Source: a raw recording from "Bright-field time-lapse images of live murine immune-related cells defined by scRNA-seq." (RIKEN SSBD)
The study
The depositors filmed single live mouse cells in bright field, then isolated each with an automated cell picker and assigned its type by single-cell RNA sequencing. One set covers three cell lines (T cell, leukemia, hematopoietic progenitor), the other primary blood CD4+ T, CD8+ T and B cells.

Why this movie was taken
It is one of many recordings linking a cell's label-free appearance to its sequenced type, and was not chosen for any event. This cell was typed as the leukemia line; the file name suggests the three lines were imaged as a mixture. Greyscale transmitted light, one focal plane, 20x objective (Nikon Ti2-E); brightness is optical contrast and depends on focus, not a reporter. 30 frames, 1 min apart, 0 to 29 min. The field is a 32 x 32 µm crop, enlarged 4x to 400 x 400 px (0.08 µm per pixel), with fixed contrast and no averaging. The crop appears re-centred on the cell in each frame, so travel across the dish cannot be read. No treatment is recorded; medium, temperature and substrate are unknown.

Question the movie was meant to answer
What do the outline, surface and internal texture of this cell look like, and do they change over 29 min?

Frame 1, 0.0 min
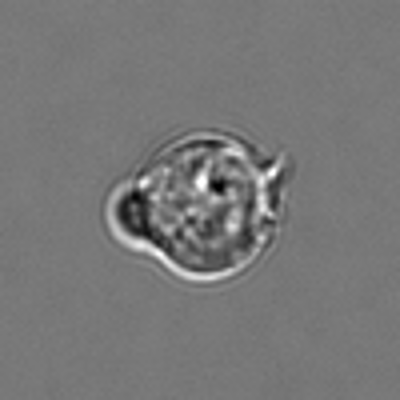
This is a single mouse leukemia-line cell, a blood-lineage cell of the kind that usually grows unattached or only loosely attached. Its shape reflects a balance between internal pressure and the actomyosin cortex, a thin contractile actin mesh tied to the plasma membrane. Where the cortex weakens or detaches, pressure can push out a smooth, rounded bleb; where actin polymerises against the membrane, thin ruffles or spikes form. With no label and no recorded treatment, the movie asks how outline, surface and interior texture behave over 29 min in a cell whose type is known from its RNA.

The cell is already polarised. Its body is roughly 10–12 µm across, and one side carries a smooth, broad-based dome about 5 µm wide that holds few granules, as expected of a bleb or a blunt bleb-like pseudopod. The opposite side bears a pointed, folded projection, probably an actin-rich ruffle or a trailing, retracting tail; one frame cannot say which end leads. The body is packed with granular contrast, probably organelles and nuclear texture, but no nuclear boundary can be traced with confidence. The continuous outline and the lack of many blebs or fragments give no sign of lysis or late apoptosis.

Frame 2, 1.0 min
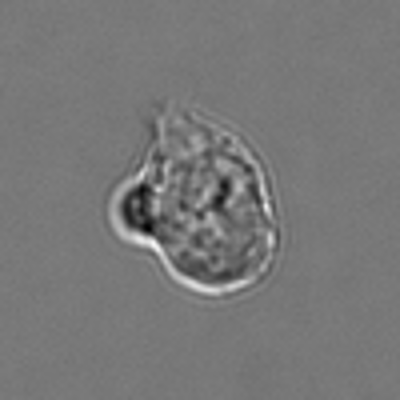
The cell is rebuilding its surface within a minute. The folded projection opposite the dome has gone, leaving a nearly smooth edge there, while a broad, faint extension with fine pointed tips has grown about 90° away, lengthening the cell along that axis from roughly 12 to 15 µm. Its low contrast suggests a thin sheet, and its ragged tip fits actin polymerising against the membrane better than a pressure-driven bleb. The loss of the first fold makes a transient ruffle likelier than the lasting trailing tail I had allowed for.

The dome keeps its place on the cell and its width of about 5 µm. Read against the faint fixed texture of the background, the cell has meanwhile moved about 2 µm, with the dome on the trailing side. A single step could be stage jitter, but it points to a uropod-like rear; a bleb stabilised by rebuilt cortex is also possible. The steady dome argues against simple in-plane rotation, although rolling about its axis could contribute. The granules have rearranged, but focus may explain part of that.

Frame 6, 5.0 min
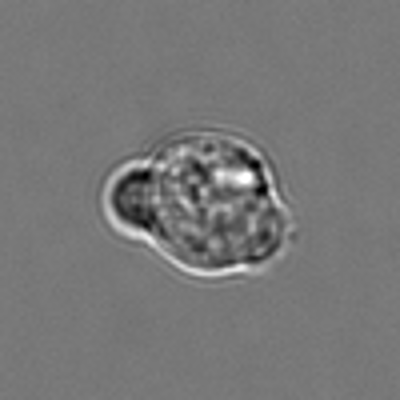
The cell is travelling with the dome at its rear while the rest of its surface turns over from minute to minute. Against the faint fixed texture of the background it advances about 11 µm in four minutes, and the dome trails at every step, as a uropod does in migrating leukocytes. Stage drift or a current could mimic this, but neither would by itself keep the dome behind.

The thin sheet rounds into a broad lobe by 2 min and is then drawn in, so the cell shortens from about 15 to 12 µm across the dome axis and becomes longest along it. Fine spikes form away from the dome, including a finger about 2 µm long at 3 min that is gone a minute later, probably short-lived actin bundles.

A high-contrast fold appears beside the dome at 4 min, and a similar feature lies near the opposite edge at 5 min. Either could be a ruffle folded over the cell or a fluid-filled pocket; the gap is too long to call them one structure.

The dome persists in every frame, becoming broader-based and then more sharply necked, at about 6 µm wide. This weakens the case for an ordinary short-lived bleb.

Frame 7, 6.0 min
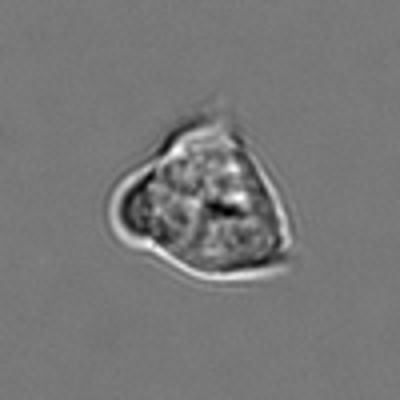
The cell goes from rounded to nearly triangular within a minute, its surface drawn into two corners away from the dome. One corner ends in a faint, tapering process reaching about 2 µm beyond the body, and the other in a thin ridge. Both probably contain actin-rich ruffles or short bundles. The nearly straight edge between them, about 9 µm long, fits a membrane and cortex under tension between two supported points. Those points could be adhesions or stiff protrusions, and bright field cannot separate them.

The dome remains, but its neck has flattened on one side while a notch persists on the other, so it merges more into the body. That fits a shape-changing pole better than a fixed, sealed-off bleb.

The strong fold at the far margin is replaced by a smaller, high-contrast feature deeper in the outline. A ruffle collapsing inward or a forming fluid pocket could produce this, but continuity is unproven and focus or tilt could contribute.

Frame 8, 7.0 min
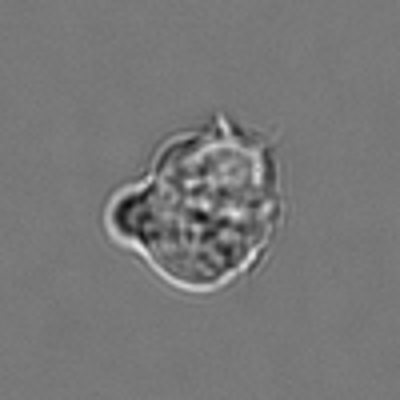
The cell rounds up again within a minute: it gives up both corners and the straight edge between them, and its main body is now a convex mass about 10 by 12.5 µm. If adhesions held those corners, they were brief; short-lived protrusions that lost support, or a change in tilt, fit as well. Near the former tapering corner stands a sharp spike about 2 µm long, probably an actin bundle or a ruffle seen edge-on.

On both sides of this spike, a smooth, granule-poor rim about 1 µm deep now lies outside a bright inner arc. The membrane may have lifted off its cortex as shallow blebs, with the arc marking the old cortex, or a thin actin sheet may overlap the body out of focus.

The dome narrows to about 5 µm and regains notches on both sides, so its neck constricts and relaxes reversibly, possibly through cortical contraction. The dark slit inside has given way to smaller spots, which weakens the case for a lasting fluid pocket.

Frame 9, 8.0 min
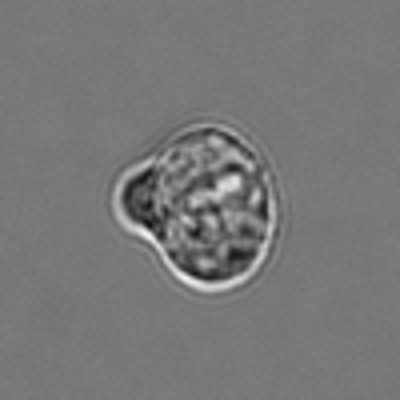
The cell has withdrawn or absorbed its fine protrusions and now has its smoothest outline of the recent frames. The 2 µm spike is gone and an unbroken convex edge crosses its site, so that actin bundle or ruffle probably collapsed within a minute, though it may have tilted out of focus.

The bright inner arc has broken up, leaving a short segment and a thinner granule-poor band under the margin. If the rim was a shallow bleb, this fits the old cortex dissolving while a new one forms under the membrane; a thin sheet drawn back into the body would look similar.

The dome stays about 5 µm wide, but the notch on the former spike side has opened into a gentle slope while the other remains. The neck therefore relaxes unevenly, perhaps through local changes in cortical tension. Inside, a bright patch about 4–5 µm long has appeared: a fluid pocket, a surface fold or a focus effect could each produce it.

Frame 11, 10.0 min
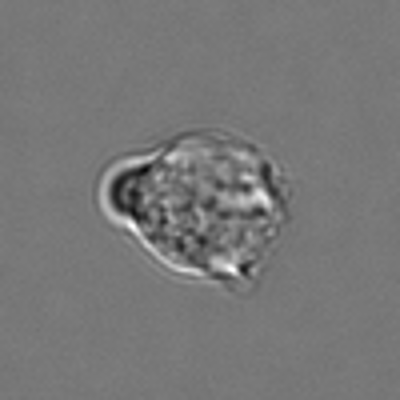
The cell has resumed ruffling on its leading side, away from the dome, within two minutes of its smoothest outline. By 9 min a small spike breaks the edge opposite the dome. By 10 min that margin is ragged and faint with a dark fold along it, and a sharper fold with a thin flap has formed farther round. The dome keeps its crisp rim, so whole-cell defocus alone cannot explain the change, though tilt could. Renewed actin polymerisation lifting thin, folding sheets is likelier.

The cell also lengthens along the dome axis, from about 14 to 15 µm, and narrows. The dome first tapers smoothly into the body, then rounds out again at about 5 µm wide with a clearer neck, as if cortical tension there relaxed and recovered.

Against the fixed background texture the cell advances about 6 µm in these two minutes, and the dome trails. Ruffles returning at the front of a moving cell strengthen the uropod-like reading of the dome. The large bright patch had dispersed by 9 min, so a lasting fluid pocket is unlikely; the new streak near the ruffling edge may be a surface fold.

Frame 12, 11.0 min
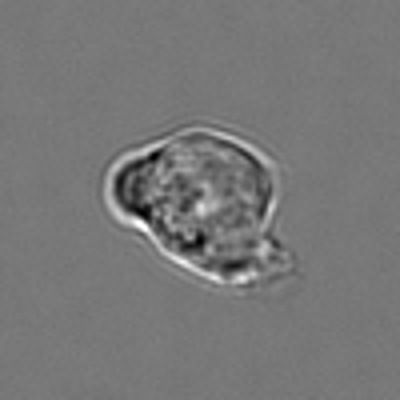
The cell has gathered its protrusions into one corner while the rest of the margin opposite the dome smooths out. The ragged edge and dark fold there give way to a continuous convex rim. The flap seen at 10 min, or a new one beside it, is now a folded, faint-edged process reaching roughly 2–3 µm beyond the body, with a notch at its base. Actin assembly has probably persisted at this site as the neighbouring ruffles collapsed. In neutrophils, protrusion raises membrane tension, which inhibits actin assembly elsewhere (PMC4900667), but this movie cannot test that here. The sharper rim may partly reflect a focus or tilt change.

The dome broadens to about 6 µm and its neck opens, mostly on the side away from the process, consistent with local cortical relaxation. The cell moves about 2 µm against the fixed background texture, with the dome behind and the process on the leading half, so this is a forward protrusion rather than a pulled-out tail. The bright streak's disappearance along with the ruffles supports a surface fold over a fluid pocket.

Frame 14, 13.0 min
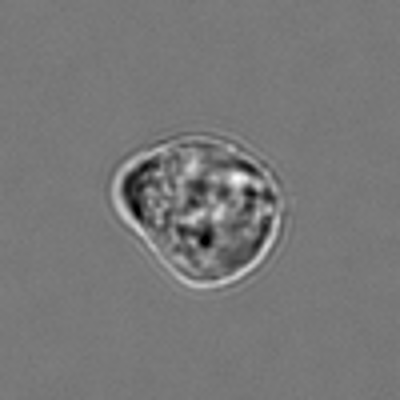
The cell shifts its protrusion and then takes it back within two minutes. By 12 min the folded corner process has gone, and a narrower one about 3 µm long stands almost directly opposite the dome. Beside it lies a granule-poor rim about 1 µm deep, whose bright inner arc runs into the process. By 13 min process and rim have gone, leaving a smooth pear-shaped cell about 12 by 13.5 µm.

This repeats the spike, rim and smoothing of 7–8 min. Continuity between arc and process now favours a thin actin sheet, folded and seen partly edge-on, over the shallow blebs I considered then, without excluding them. Its collapse probably reflects actin disassembly and cortical pull.

The dome's neck tightens at 12 min and opens again at 13 min, when granules reach closer to its cap, as if the cortical constriction had relaxed. A dark cluster, probably organelles, keeps roughly its place relative to the dome, which argues against whole-cell rolling. The process at 11 min was therefore no lasting front or tail.

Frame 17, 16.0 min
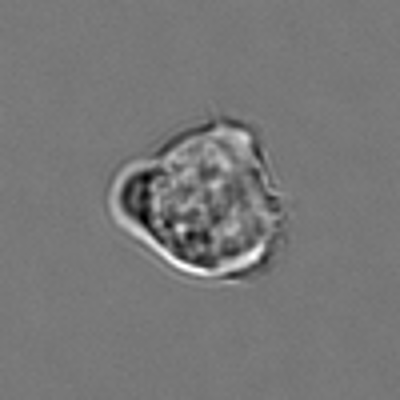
The cell restarts ruffling around its leading half, facing away from the dome. By 14 min a folded corner rises obliquely opposite the dome. By 15 min a smooth convex edge has replaced it, and a granule-poor band about 1 µm deep lies outside a bright inner arc farther round the margin. By 16 min a broad corner stands near the first site again, the edge opposite the dome is finely ragged, and a thin flap lies where the band was. Local actin assembly probably starts and collapses at several sites within about a minute. Coexisting ruffles at 16 min weaken the idea from 11 min that one protrusion suppresses the rest, and the band's ragged successor favours a thin actin sheet over a bleb.

Against the fixed background texture the cell advances about 7 µm in these three minutes on a nearly steady heading. Individual ruffles come and go, so none of them alone sets the direction; the lasting front–rear axis does so better.

The dome tapers into the body, then regains notches on both sides at 15 min and keeps one at 16 min, about 5 µm wide. Granules now stop near its base, as if cortical contraction at the neck had helped exclude them. The dark organelle cluster stays roughly in place, again arguing against rolling.

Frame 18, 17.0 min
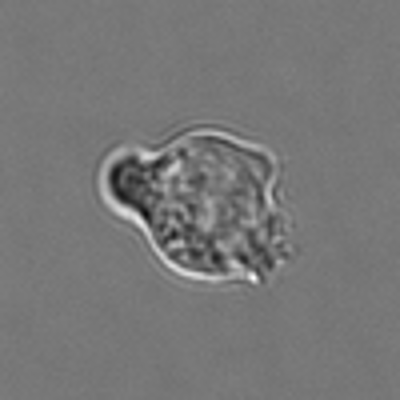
The cell now concentrates its ruffling at its front, almost directly opposite the dome. The finely ragged edge of 16 min has become a faint, frayed zone about 5 µm across, flanked by a sharp spike, and the cell lengthens along the dome axis from about 14 to 16–17 µm. Actin assembly probably pushes out thin, folded sheets here, with the spike a bundle or a fold seen edge-on. Against the fixed background texture the cell moves about 3–4 µm, turning toward the frayed zone, as expected if these sheets pull or push the body forward.

The neighbouring broad corner has smoothed into a rounded shoulder with a continuous rim, enclosing a granule-poor pocket outside a faint inner arc. A shallow bleb over the old cortex fits this smooth shape, so blebbing stays possible at this site, although a ruffle settling back or a focus shift could look similar.

The dome, still 5–6 µm wide, regains notches on both sides, as cortical contraction at the neck would produce. Fine texture nevertheless reaches into its base, which weakens my 16 min suggestion that neck contraction excludes granules. The dark organelle cluster has broken into scattered spots and can no longer be followed confidently.

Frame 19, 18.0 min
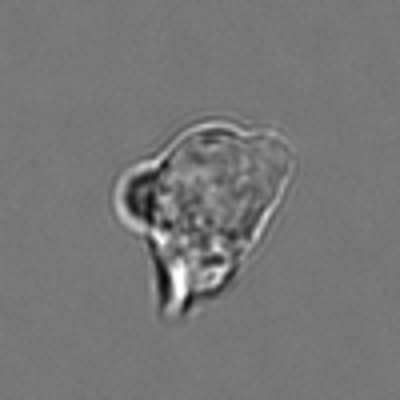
The cell reorganises its surface within a minute, replacing the frayed ruffle opposite the dome with a stout process right beside the dome's neck. The process is about 2–3 µm thick and reaches some 6–7 µm from the dome's notch, the bulkiest protrusion so far. Its bright core and dark flanks reverse the contrast of the cell's other edges, so it probably lies at another height, perhaps as a curled ruffle lifted off the dish. A small rounded lobe with a bright pocket joins it to the body, as folding membrane could produce.

On the far side, the shoulder swells into a broad, faint-rimmed lobe, and the inner arc is no longer visible as fine texture fills it. A bleb taking in cytoplasm fits, though so does a spreading sheet. A straight edge about 9 µm long links the two protrusions, suggesting cortical tension as at 6 min.

Against the fixed background texture the cell's centre gains only about 1 µm, its smallest step so far, while the dome's tip still closes up behind it by nearly 3 µm. The dome persists, 5–6 µm wide, with a dark band across its base where granules stop. A protrusion this large beside it shows that ruffling is not confined to the leading side, even though the dome still trails.

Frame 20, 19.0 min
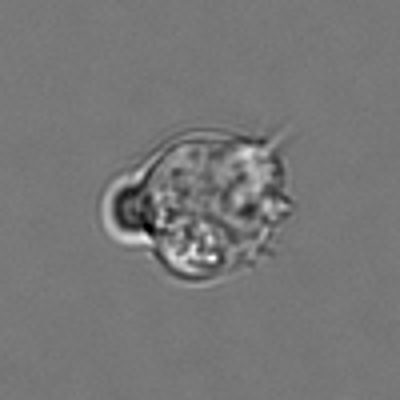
The cell withdraws its bulkiest protrusion within a minute and returns to ruffling on the side away from the dome. The stout process beside the neck has gone, and a smooth convex margin now crosses its base, so it was probably a transient ruffle or fold that lost actin support and was pulled in. Just inside that margin lies a bright, coarse patch about 4–5 µm across. It could be membrane folded back over the body, or small fluid pockets trapped as the ruffle collapsed, but a focus change could also heighten its contrast.

The broad far lobe and straight edge are gone too, leaving a rounded body about 12 µm across. A straight, thin spike about 3 µm long, probably an actin bundle, stands near the lobe's former site, with a small point and frayed edge farther round.

The dome, about 5–6 µm wide, is more sharply necked, consistent with cortical contraction. Against the fixed background texture its tip moves up by 2–3 µm and the cell's centre by about 4 µm, partly because drawing in the process shifts that centre. The cell swings toward the side that carried the far lobe. A smooth trailing cap and renewed ruffles ahead restore the simple front–rear arrangement.

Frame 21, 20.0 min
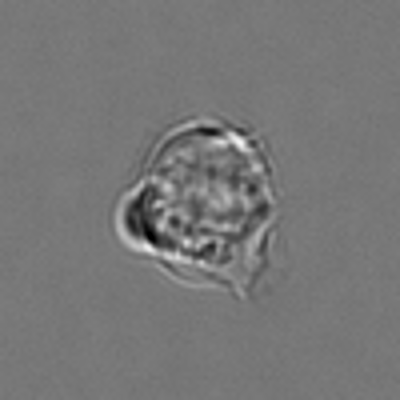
The cell gathers its ruffling into one clear, triangular sheet obliquely opposite the dome. The thin spike, the small point and the frayed edge have all gone within a minute. The new sheet spans about 6–7 µm along the margin, reaches some 3 µm beyond the granular body and ends in a sharp tip. Its folds and lack of granules fit a thin actin-driven protrusion that excludes organelles. Against the fixed background texture the cell moves about 3 µm with the dome behind, but heads to the other side from the sheet, so this protrusion has not yet steered it.

A shallow, granule-poor crescent 1–2 µm deep runs from the sheet toward the dome, outside a nearly straight bright line. Continuity with the sheet favours a ruffle's edge, though a shallow bleb over old cortex would look similar. The bright, coarse patch of 19 min has largely disappeared from this side, which favours transient folding or focus over lasting fluid pockets.

The dome flattens and widens slightly to about 6 µm as its neck opens and texture reaches its base, probably because cortical constriction relaxed; tilt could contribute.

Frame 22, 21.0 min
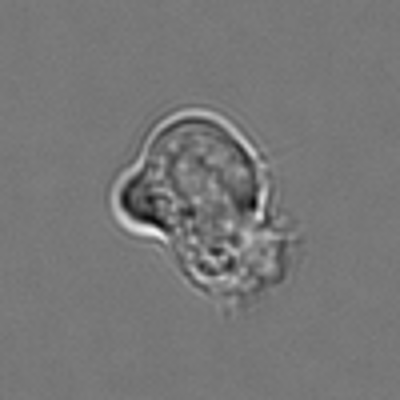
The cell enlarges its protruding region within a minute, turning the triangular sheet into a broad, ragged lobe obliquely opposite the dome. Fine points fringe this lobe, including a thin spike about 2–3 µm long, so actin assembly has probably persisted here rather than collapsing as at earlier sites. The cell now spans about 16 µm from the smooth far side of the body to the lobe's tips.

Coarse granules now fill much of the lobe, and the clear crescent and its straight inner line have gone. Cytoplasm and organelles probably moved into the protruded space, so the organelle exclusion I described at 20 min was temporary; ruffles folded over the cell could add to this texture. A fine-textured oval beside the smooth far side, about 6–7 µm across, may be the nucleus. The lobe's faint edge fits a thinner region, though a change of focus or tilt may sharpen the contrast with the smooth body.

The dome stays about 6 µm wide, with a deep notch on the lobe side and texture reaching into its base. Against the fixed background texture the cell advances about 2 µm and the dome follows, so the smooth–ruffled polarity matches the direction of travel, even though the lobe stands to one side of it.

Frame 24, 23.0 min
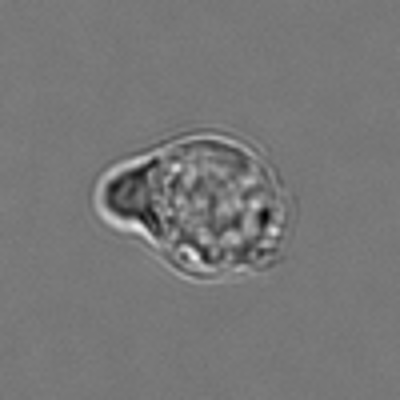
The cell draws in its ragged lobe and rounds up, so that protrusion too was short-lived despite its size. At 22 min the lobe is still frayed, lies more nearly opposite the dome, and is linked to the neck by a straight, faint edge about 7 µm long. By 23 min its fringe has gone, and the cell has shortened from about 17 to 16 µm. Actin support probably failed and cortical tension pulled the lobe back. Coarse granules, a dark spot and a small bright pocket near its former site may be folded membrane or fluid trapped during collapse, though focus could heighten them.

Advance stalls with this collapse. Against the fixed background texture the dome's tip follows by about 2 µm to 22 min but by only about 0.5 µm in the next minute, while the body's centre shifts mainly sideways as the lobe is drawn in. The dome lengthens and tapers smoothly into the body as its notches shallow, perhaps because its tip is held while the body moves.

Granules now stop at a sharp boundary across the dome's base, leaving about 4 µm of granule-poor cap. Exclusion with the neck open further weakens my 16 min idea that constriction holds granules out; a dense actin network filling the dome is a possible alternative. The crisp dome beside a fainter body rim suggests they lie at different heights.

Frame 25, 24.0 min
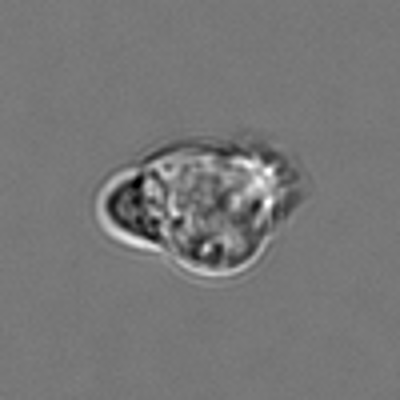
The cell starts ruffling again within a minute, but along a neighbouring stretch of margin obliquely opposite the dome that was smooth at 23 min. A faint, frayed fringe now spans about 7 µm there and reaches 2–3 µm beyond a bright, broken inner band, probably thin actin-driven sheets folding where they leave the thicker body. The site of the collapsed lobe has meanwhile become a crisp convex rim, so actin assembly seems to have shifted sideways rather than restarted in place. The margin between fringe and dome has reversed its contrast, so part of this side may simply lie at a different height.

The new fringe has not yet restored the cell's advance. Against the fixed background texture both cell and dome move only about 1 µm, less than half the usual step, so ruffling alone is not enough; the sheets may not yet grip the dish.

The dome shortens and broadens to about 6 µm, with notches back on both sides, as cortical contraction at its base would produce. Dark spots and coarse texture now enter its base and blur the sharp boundary of 23 min. If a dense actin network excluded granules then, it was neither permanent nor complete. A dark spot and a small bright pocket remain near their earlier places in the body, arguing against rolling.

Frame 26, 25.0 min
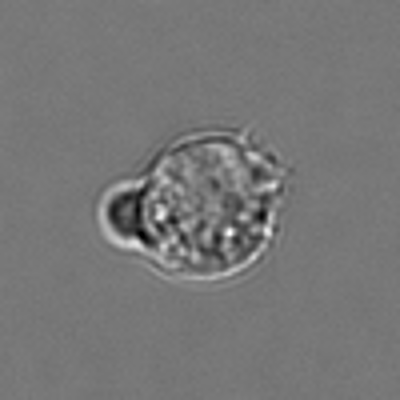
The cell pulls in its frayed fringe and rounds its body while squeezing the dome. The fringe opposite the dome shrinks to short, folded teeth and a small point reaching about 1–2 µm, shortening the cell from about 16 to 15 µm. Actin sheets there have probably partly collapsed. With little protrusion left, the cell almost stands still: against the fixed background texture it moves well under 1 µm, its slowest minute so far. The neighbouring margin is again a crisp convex rim, so its reversed contrast at 24 min probably reflected a brief change in height or focus.

The dome narrows from about 6 to 5 µm, with clear notches on both sides, and the dark spots in its base have gone. Cortical contraction at the neck may have pushed cytoplasm and organelles back into the body. Granules now stop at an arc that continues the body's round contour across the dome's base. This would fit a cortical barrier beneath a bleb-like cap, though overlapping heights could produce a similar line. Constriction and exclusion coincide again, but the open-necked exclusion at 23 min means constriction cannot be the whole explanation.

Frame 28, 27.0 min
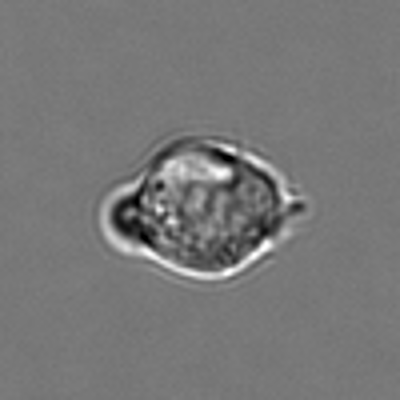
The cell moves off again as it replaces its broad fringe with one narrow process, becoming lemon-shaped and about 16–17 µm long. By 26 min the teeth have mostly shrunk and a hooked process about 2 µm long stands obliquely opposite the dome. At 27 min a straighter process lies almost directly opposite, and the formerly ragged margin is smooth and nearly straight. Against the fixed background texture the cell regains speed, advancing about 2 µm and then more than 3 µm with the dome behind. Dome and process shift around the body in the same sense, by roughly 10°, so one surviving process and a small in-plane turn are plausible. If it is one process, it travels forward with the cell instead of staying fixed to the dish, so an actin bundle or folded sheet at the front fits better than a retraction remnant.

The dome tapers into the body at 26 min as texture enters its base, then regains a notch, mainly on one side, and widens to about 6 µm. A bright spot remains inside despite the renewed neck, again weakening simple exclusion by constriction.

A bright patch about 6 µm long, with a dark streak beside it, appears under the smoothed margin within the last minute. It resembles the 8 min patch: collapsed ruffle membrane is likely, but trapped fluid or focus could contribute.

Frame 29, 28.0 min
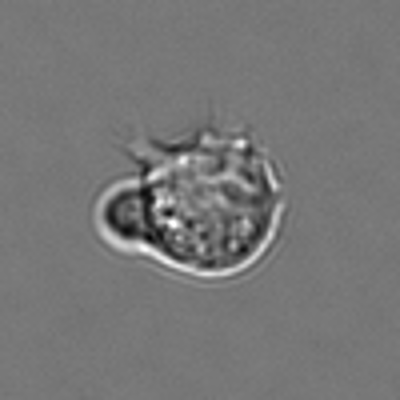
The cell shifts its ruffling within a minute from the pole opposite the dome to the flank that was smooth at 27 min. The narrow process has gone, shortening the cell from about 17 to 15 µm, so it was not a lasting leading structure. A ragged fringe about 10 µm long now runs from the dome's neck around that flank, with a faint pointed process reaching 3–4 µm, a hair-thin spike about 2 µm long, and concave edges between the points. Actin sheets and bundles probably rose here together, with membrane stretched between them.

The bright patch that lay under this margin has given way to winding folds. My 27 min reading of it as collapsed membrane now looks less likely than a ruffle already rising over the cell's upper surface, though focus could contribute.

The dome stays about 6 µm wide, with a deep notch on the ruffling side and a dark band across its base where coarse granules stop. Against the fixed background texture the cell advances about 4 µm, one of its longest steps, still straight away from the dome although the visible ruffles lie to the side. As at 18 min, ruffling beside the dome shows that protrusion is not confined to the front; the direction of travel follows the dome axis more than the ruffles.

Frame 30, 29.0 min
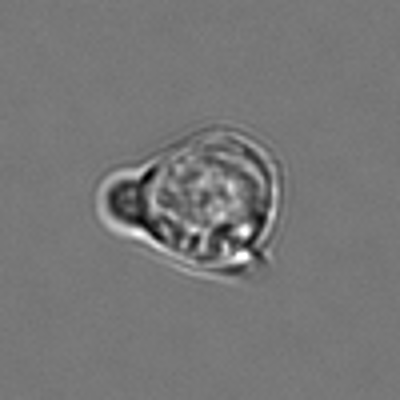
The cell has exchanged sides again, smoothing the flank that was ruffling and forming a small new fold on the flank that was smooth. The 10 µm fringe, its process and its spike are gone within a minute. In their place is a continuous convex rim over nested arcs and a granule-poor band 1–2 µm deep. Collapsed sheets settling onto the body would fit, though shallow blebbing over old cortex remains possible. Obliquely opposite the dome, a short pointed fold and a thin flap now break the rim beside two bright spots, probably folded membrane or trapped fluid.

Fine texture fills a rounded area about 7–9 µm across, with coarser spots crowded along the newly folded flank. This may be the nucleus with organelles displaced around it, but focus could produce the same separation.

The dome narrows from about 6 to 5 µm, with a dark band across its base, consistent with cortical contraction. The cell moves about 3 µm more against the fixed background texture, bringing its net displacement to about 64 µm in 29 min, along a nearly straight path with the dome trailing at every step. The dome is the one lasting surface structure and sits where a uropod would, while ruffles turn over in about a minute or two; whether it is built like a uropod or like a stabilised bleb remains unresolved without molecular labels.

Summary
This leukemia-line cell migrates with one smooth pole at its rear while it continually rebuilds the rest of its surface. Against the faint fixed texture of the background it moves about 64 µm in 29 min, roughly 2.2 µm/min, on a nearly straight path (net distance 0.9 of path length), and at every step the dome trails. It nearly stalls from 23 to 25 min, at under 1 µm/min, after a large lobe collapses, then recovers to 3–4 µm/min by 27–29 min. Actin assembly probably raises thin sheets, folds and spikes, and loss of actin support plus cortical tension draws them back. A folded projection at 0 min was gone at 1 min, replaced by a sheet elsewhere. The outline was smooth at 8 and 13 min, frayed opposite the dome at 17 min, and carried a stout process beside the dome's neck at 18 min. A sheet formed at 20 min, enlarged into a ragged lobe by 21 min and was withdrawn by 23 min. Ruffling covered one flank at 28 min, then gave way to a small fold on the other side at 29 min. Most protrusions lasted a minute or two. The dome, about 5–6 µm wide, appeared in every frame, while its neck repeatedly tightened and opened, probably as local cortical contraction changed. No division, lysis or late apoptosis was seen.

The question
The movie answers this for outline and surface: a rounded or pear-shaped granular body, usually 11–13 µm across, with a smooth trailing dome and changing ruffles elsewhere. The frames at 0, 8, 17, 23 and 29 min show both the constant dome and the changing margin. Interior texture also changes, from coarse patches at 8 min to finer texture at 17 min and a fine rounded area beside coarser spots at 29 min. Here the answer is weaker, because focus, tilt and overlying folds alter contrast, and the nucleus can only be suspected, at 21 and 29 min. Travel is not visible in the re-centred frames but can be read from the background texture; stage drift or fluid flow could add to it. Other recordings of the set make drift an unlikely full explanation: a round leukemia-line cell moved under 1 µm net, and another with a knob moved away from that knob in 16 of 17 readable steps. These few cells cannot show which features are typical of the leukemia line; the round one had no dome at all.

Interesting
The dome outlasts every ruffle and marks the rear. Other migrating leukocytes carry an actin-rich lamellipodium in front and a uropod behind (PMC2808253), and this cell fits that plan. Confidence in the trailing position is high, but a bleb stabilised by rebuilt cortex could sit there too. Ruffles beside or oblique to the travel direction (18, 20 and 28 min) hardly change the heading, so the lasting rear may set it more than any one protrusion. Imaging labelled actin, myosin II and ezrin every few seconds, with uncropped tracking, and inhibiting Rho kinase would test this.

Coarse granules often stop at the dome's base, even when its neck is open (23 min), yet sometimes enter it (24 min). A dense actin network or cortical barrier might restrict them intermittently. Confidence is low to moderate, because overlapping heights can mimic a boundary. Z-stacks with actin and organelle labels, before and after mild actin disruption, would test this.

Bright patches or spots appear near collapsed ruffles (19, 23 and 29 min). They could be folded membrane or fluid being taken up by macropinocytosis. Confidence is low, since most disperse quickly. Fluorescent dextran in the medium, followed by washout, would show whether sealed vesicles form.

